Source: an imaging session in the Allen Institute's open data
# Half a millimetre of history: motor cortex between the trials of a one-neuron task

A mouse has just earned a drop of water by activating one neuron in its motor cortex. It drinks for about two seconds, and most of the recorded cells go quiet. A second or two after the licking stops, one of them often comes on. It stays active through the pause and bursts as the next trial begins, much like a cell preparing an action.

Yet its activity does not predict how long the next trial will take. It follows how the last one ended. When the water spout stopped half a millimetre to a millimetre closer than usual, the cell was twice as active, although the reward was the same.

In this session several such bystanders marked particular moments of the task. The neuron that controlled it burst about as often between trials as during them, and won most of its rewards simply by bursting often.

## The circuit and the task

Layer 2/3 of motor cortex combines input from sensory cortex and thalamus with local excitation and inhibition, and passes the result to deeper output layers. A brain-computer interface gives one of its cells a direct effect on the world. Earlier work with this task found that mice raise the chosen cell's activity within tens of trials, while most surrounding cells change little (Daie and colleagues, bioRxiv, 2026).

Here, 22 hand-picked cells were followed 125 micrometres deep in the primary motor cortex of an eight-month-old female mouse. Her excitatory neurons expressed the slow calcium indicator GCaMP6s. Activity is given as the percentage rise in fluorescence over baseline, or as a count of events: sharp rises that probably reflect bursts of spikes. About three and a half minutes of usable rest preceded 20 minutes of task. Her earlier training is not documented.

Each trial began with the spout withdrawing and a tone sounding. Whenever one cell, the conditioned neuron, was brighter than a fixed threshold, the spout advanced in steps of 0.55 mm, faster the brighter the cell. Eleven steps within ten seconds made water available. The mouse succeeded on 67 of 87 trials, in a median of 4.3 seconds, and collected the water within about a tenth of a second. The next trial waited until the conditioned neuron was quiet.

Until then, the spout stayed where it had stopped. Seven misses left it far away, at two steps or fewer, and 13 left it near, at seven to ten steps. On 16 rewarded trials it overshot by one or two steps. These accidents help to separate the reward from the position of the thing that delivers it.

The protocol also commanded a blue light after every trial, labelled as photostimulation but with no documented target. It began as drinking ended or as a miss timed out, and lasted one to six seconds, longer when the preceding trial and its pause had been long.

## 1. An after-drink cell reflects how the last trial ended

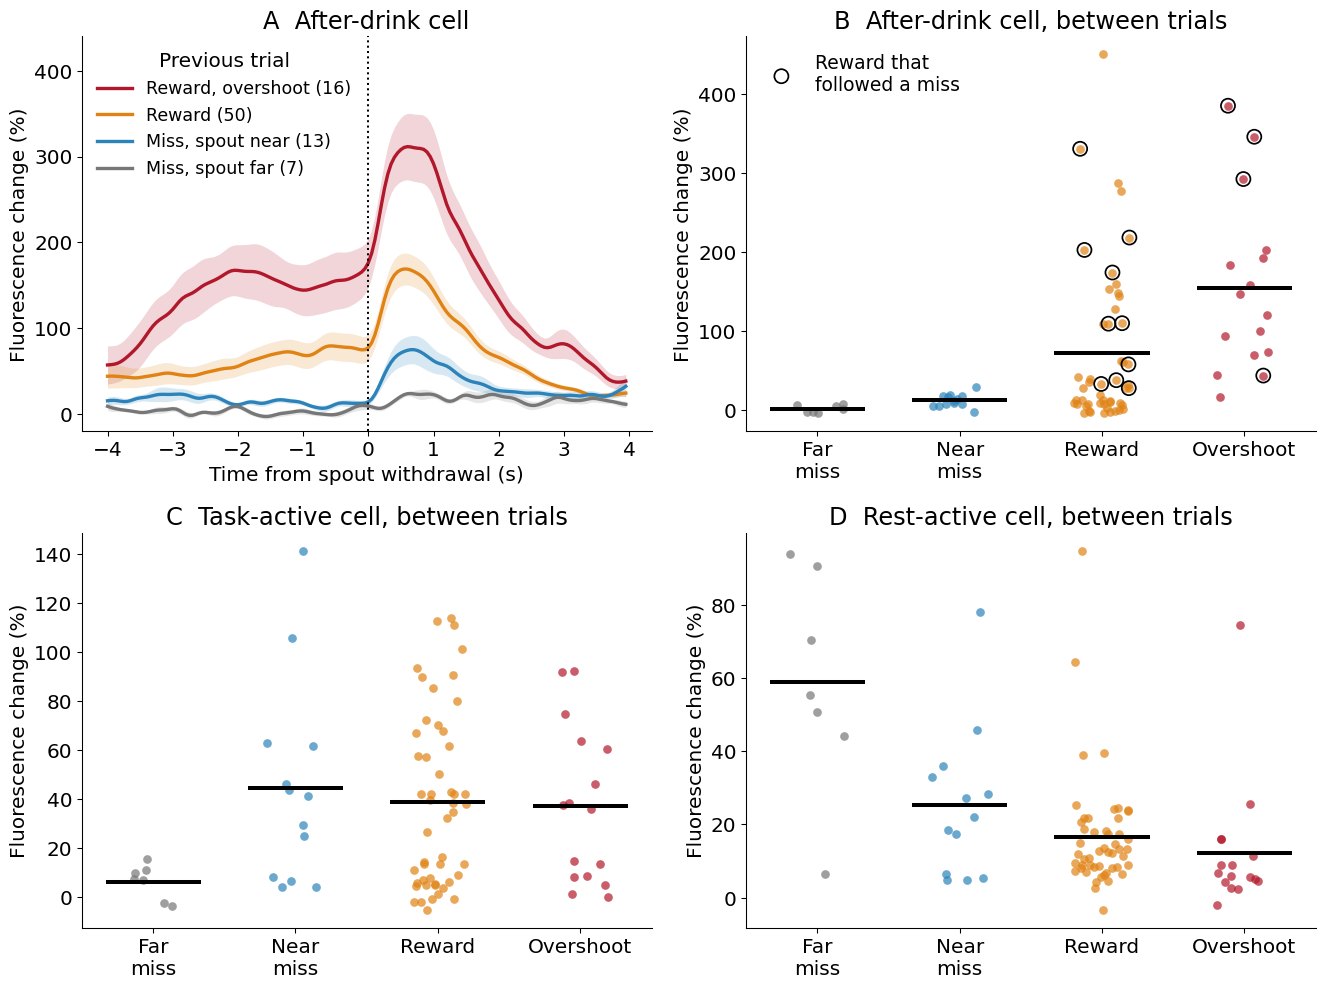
*Three cells, with trials grouped by how the previous one ended. Shading is the standard error. Dots show the last 1.8 seconds of single pauses, and bars their means.*

The after-drink cell produced no events during drinking. It then became active in 37 of the 67 pauses that followed a reward, a median of 1.6 seconds after licking ended. It did so in only one of the 20 pauses that followed a miss, although these offered about as much time and included the same light command.

That alone would suggest a memory of success. But the cell also distinguished among successes. It fired after 15 of 16 overshoots and after 22 of 51 ordinary rewards. Late in the pause, its fluorescence averaged 154% above baseline after an overshoot, 72% after an ordinary reward, 12% after a near miss and about zero after a far miss.

The difference between the two kinds of reward (p = 0.0008) survives allowance for having examined 22 cells, and it appeared in both halves of the session. Overshoots came from larger bursts of the conditioned neuron and brought longer drinks (2.8 against 2.1 seconds). The difference remained after accounting for both, for time in the session and for the length of the pause (rank correlation 0.48).

Position was not the whole story. With the spout in the same place, the cell averaged 131% after the ten ordinary rewards that followed a miss, and 58% after the other 40 (p = 0.004, noticed after the fact). Those ten also had shorter drinks and longer lights, so this need not be a memory of the miss.

When the spout withdrew, the cell jumped further, reaching half its rise in about a quarter of a second. It reached 302% after an overshoot, 160% after an ordinary reward, 67% after a near miss and 18% after a far miss, partly on top of its existing activity. The tone was the same on every trial, so the tone alone cannot explain this. Nor can a general brightening of the tissue: a nearly silent cell ranged only from 8% to 25% across the same conditions.

One plausible mechanism is touch, or a posture the mouse adopts when something sits close to her face. In the published version of this task, a pole on the spout signals its position to the whiskers. Neurons in whisker sensory cortex are known to be tuned to the distance of a nearby surface (Sofroniew and colleagues, eLife, 2015), and motor cortex could inherit such a signal. Whisker contact was not measured here, so this is a guess. Having drunk may matter as well, because every rewarded position was closer than every missed one.

Daie and colleagues describe population activity that rises after reward, persists until the next trial and predicts a faster one, like motor preparation. This cell has that time course, but its level did not predict the next trial's duration (correlation 0.04). One cell does not overturn their reading. It does show that such activity can carry the leftovers of the previous trial.

## 2. After the worst misses, two cells looked as they did at rest

A task-active cell was almost silent at rest, with a single event, and produced 93 during the task. In the pause it averaged 5% above baseline after a far miss and 44% after a near miss (p about 0.02, uncorrected). Reward added nothing: the cell averaged 38% after ordinary rewards and 36% after overshoots. It too responded briefly when the spout withdrew.

It was a poor gauge of distance, however. It stayed quiet in 32 of the 79 pauses with the spout near, and within single trials it did not reliably follow the spout's advance.

A rest-active cell, with about twice as many events at rest as in the task, did the opposite. It averaged 59% after far misses and 17% after all other trials (p = 0.001, uncorrected).

Far misses were trials on which the conditioned neuron barely crossed its threshold. They may have been lapses of engagement, in which the circuit slipped back towards its resting pattern. A response to the nearby spout remains possible, and seven far misses cannot separate the two.

## 3. The conditioned neuron succeeded mainly by bursting often

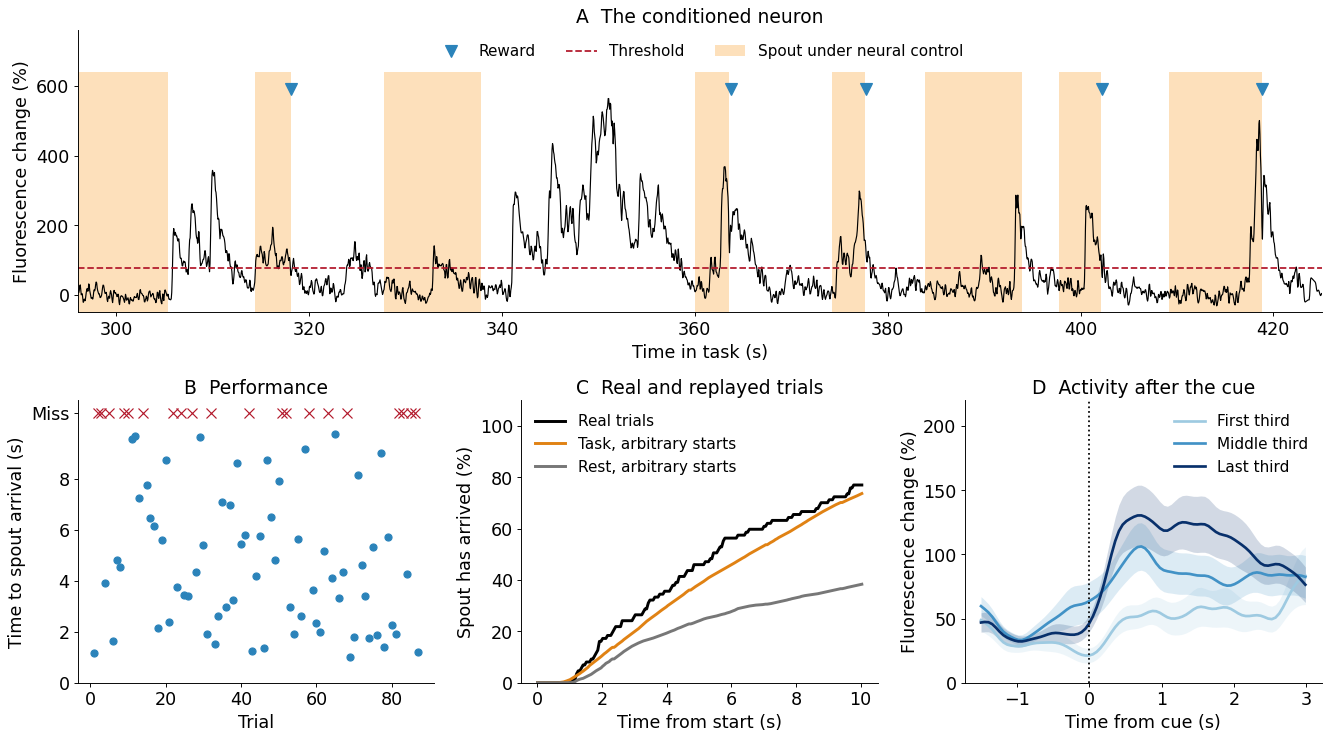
*A: two minutes of activity, including a long episode that earned nothing. B: every trial. C: real trials compared with the same rule replayed from arbitrary quiet moments. D: activity after the cue in each third of the session.*

The conditioned neuron produced large bursts, typically about 250% above baseline. They came 11.2 times a minute while the spout was under its control, and 9.6 times a minute between trials once drinking is excluded. Half of its 190 bursts fell outside the period in which they could move the spout.

A typical excursion above threshold lasted about two seconds, but the ten longest lasted 6 to 18 seconds. Eight of those began between trials, where they could only delay the next chance of water.

Timing contributed little to the success rate. A simple rule converting the neuron's brightness into spout travel reproduces 85 of the 87 real outcomes. Started at arbitrary quiet moments in the task, the same rule succeeds 74% of the time, against 77% for real trials, although those replays still include bursts made during real trials. Rewards within three seconds were also not clearly more common on real trials (26% against 20%, p = 0.14).

The neuron did appear more productive during the task than at rest. Its burst rate rose from 7.2 to 9.5 a minute, and its resting activity would have won only 38% of trials, or 53% without the requirement of a quiet start. Every equally long stretch of the task did better, at 57% or more. But the rest period was short and uneven, with its four quarters winning from 6% to 100%, and the rise in burst rate is uncertain (p = 0.1).

The other 21 cells barely changed their average rate, from 3.3 to about 3.4 events a minute, because some rose as others fell. Two gained more than the conditioned neuron.

Like its neighbours, the neuron was fairly independent. Its closest partner had a correlation of 0.25, and all 21 neighbours together predicted only 11% of its variance in held-out stretches. A modest, sustained increase in drive to a subset of cells would explain the pattern, whether it came from learning or from engagement. With a ten-second allowance and a burst roughly every six seconds, the task put little pressure on precise timing.

## 4. Its bursts may have moved earlier, without growing

The mouse won 5 of her first 10 trials, 60 of the next 71, and only 2 of the last 6. During the final minute and a half, the conditioned neuron's mean activity roughly halved, perhaps through satiety or fatigue. Trials shortened over the first 81 (p = 0.009), but not reliably over the whole session (p = 0.17).

The winning bursts did not get bigger. In the second before reward, the neuron averaged 213%, 189% and 183% above baseline across successive thirds of the rewarded trials. This differs from the growth in pre-reward activity that Daie and colleagues typically saw within a session.

What grew was activity in the two seconds after the cue, from 50% to 85% to 114% across thirds of the session, leaving out the first trial, which began mid-burst. The trend is modest (p = 0.02, or 0.06 after subtracting the level before the cue). Part of any rise after the cue is also built into the task, because trials begin only when the neuron is quiet and a quiet cell can only go up. Moments that met the same requirement without a cue were followed by 61%, 73% and 66%. The neuron clearly exceeded that expectation only in the last third (p = 0.01).

This could be an early stage of learning in which input related to the cue gains access to a cell that already bursts strongly. The session suggests that change but does not establish it.

The previous outcome had no overall effect on success, which was 75% after a miss and 77% after a reward. One exception is worth testing elsewhere. After the six misses that ended a single step short, the next trial took a median of 2.1 seconds, against 5.7 seconds after rewards (counting misses as ten seconds). Three of the session's four fastest trials were among them. A just-missed reward may energise the circuit, but this pattern was noticed after the fact and rests on six cases.

## 5. Drinking quiets most of the sampled cells

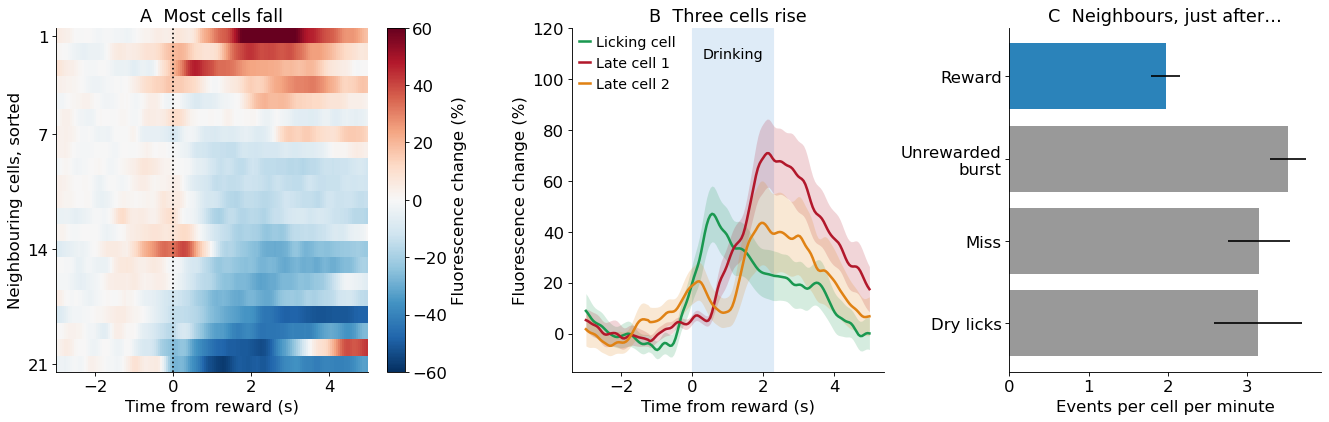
*A: each neighbour's change around reward. B: the three cells that rose. C: event rates during drinking and over equal periods after an unrewarded burst of the conditioned neuron, a miss, or the start of licking without water.*

The most widespread response was a decrease. During drinking, which lasted a median of 2.3 seconds, 14 of the 21 neighbours dimmed significantly and three brightened. The pattern across cells was similar in alternate trials (correlation 0.83) and in the two halves of the session (0.73).

The neighbours' event rate fell from 3.6 to 2.0 a minute. More than a third of them produced no event in 127 seconds of drinking, where their rates at other times predict about 50 events between them. The conditioned neuron dropped to 2.4 bursts a minute.

This was not simply the aftermath of a burst. After 97 bursts of the conditioned neuron that brought no reward, the neighbours continued at 3.5 events a minute and the neuron itself at about 10. The end of a missed trial also left the neighbours near their usual rate, at 3.2.

Brain movement is an unlikely cause. The tissue shifted by only one to two micrometres on average around reward, some cells brightened as others dimmed, and the nearly silent cell changed by just 1%. The decrease also came before the light command.

Drinking probably withdraws the drive that sustains these cells during the attempt, or recruits local inhibition. Recordings from excitatory cells alone cannot distinguish the two. Either would give the circuit a distinct boundary between one attempt and the next. Whether water is required remains open. Bouts of dry licking left the rate at 3.1 events a minute, but they were much shorter, and the difference from drinking was uncertain (p = 0.09).

## 6. Three cells take over during the drink

The three exceptions were not alike. One rose with the first licks and peaked 0.6 seconds after reward. It also rose strongly during 22 bouts of licking without water (p = 0.0002), and was four times as active in the task as at rest. It probably follows the movement of the tongue or jaw.

The other two reached half their rise only 1.3 to 1.4 seconds after reward and peaked at about two seconds, as the drink was ending. Neither responded reliably to dry licks. They may follow swallowing, the water itself, or the close of a long bout of licking.

None of the three was dependable on a single trial. Each gave a clear response to only 25–39% of rewards. Their averages form an orderly sequence, from the licking cell to the late pair to the after-drink cell, but the sequence was seldom likely to be complete on any one trial. A downstream reader would need to pool many such cells.

## 7. A waiting cell fires when the reward does not come quickly

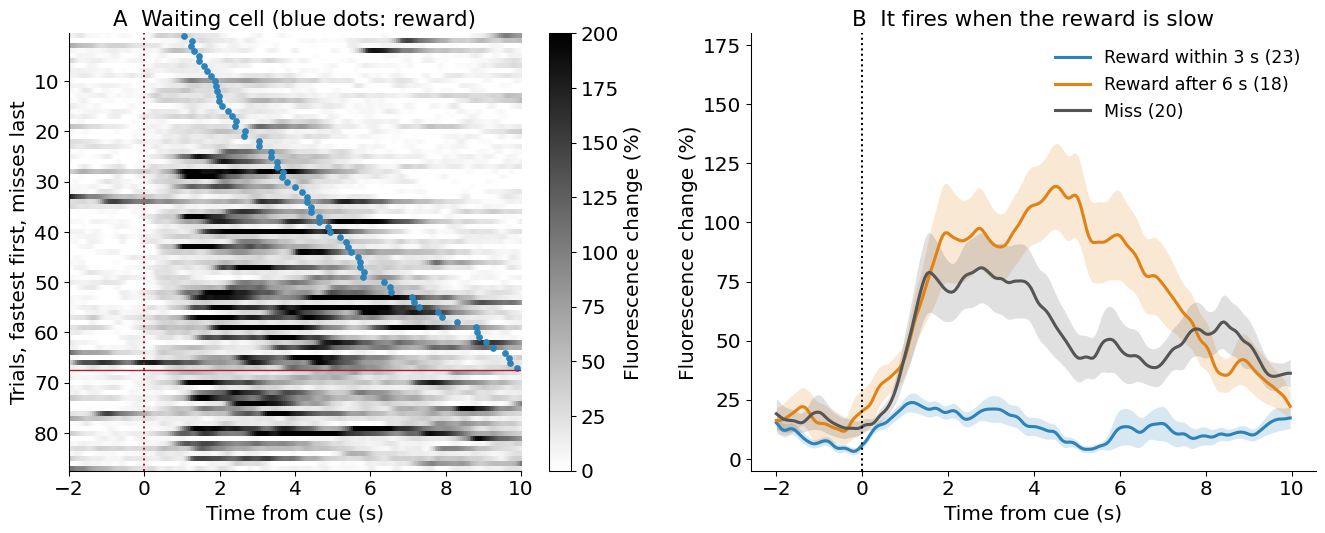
*One cell on all 87 trials, ordered by trial duration, and its average on fast, slow and missed trials. Misses lie below the red line.*

One neighbour came on about a second after the cue and could stay active for several seconds. It was largely absent from the best trials. It responded on only 2 of the 23 trials completed within three seconds, but on 22 of the 38 that lasted more than six seconds or failed. Between one and three seconds after the cue, it averaged 21% above baseline on the former and 78% on the latter. On fast trials that period overlaps the drink, but the gap had already opened before water arrived (23% against 67%, p = 0.04).

The cell did not count elapsed time or forecast failure. It was equally active on trials lasting three to six seconds, and similar on slow successes and misses. During misses it tended to fade before the time ran out, from 74% early in the trial to 46% late. It also fired when the spout had hardly any distance to withdraw, so it did not need the movement that excited the after-drink cell.

Because it followed that cell by about a second, a direct handover is tempting to imagine. Their responses were correlated across trials (0.36), but the correlation fell to a borderline 0.2 once spout position, time in the session and shared background activity were taken into account.

One guess is that the waiting cell accompanies a second effort, or a held posture, when the first attempt brings no water. A simpler possibility is that every cue starts a delayed response, which an arriving spout and the drink then cancel. Either way, its activity marks a trial that is still unresolved.

## What this session can support

These are 22 selected cells in one mouse, so the fractions describe the sample and each named cell type is a single example or a pair. The signals include light from surrounding tissue, and the spout's steps added visible jitter to some of them. Fluorescence dipped abruptly by about 4% at the light command, too quickly to reflect calcium. No single cell reliably changed its event rate when the light began or ended, but there were no trials without it. Whiskers, limbs and pupil were not measured in these data, so any of the responses could act through movement or arousal.

Within those limits, the cells around the conditioned neuron marked the spout's withdrawal, a continuing wait, the drink and its aftermath. The pause between trials still held a record of the previous one. The conditioned neuron sat among these signals and, after 20 minutes, had at most begun to follow the cue.

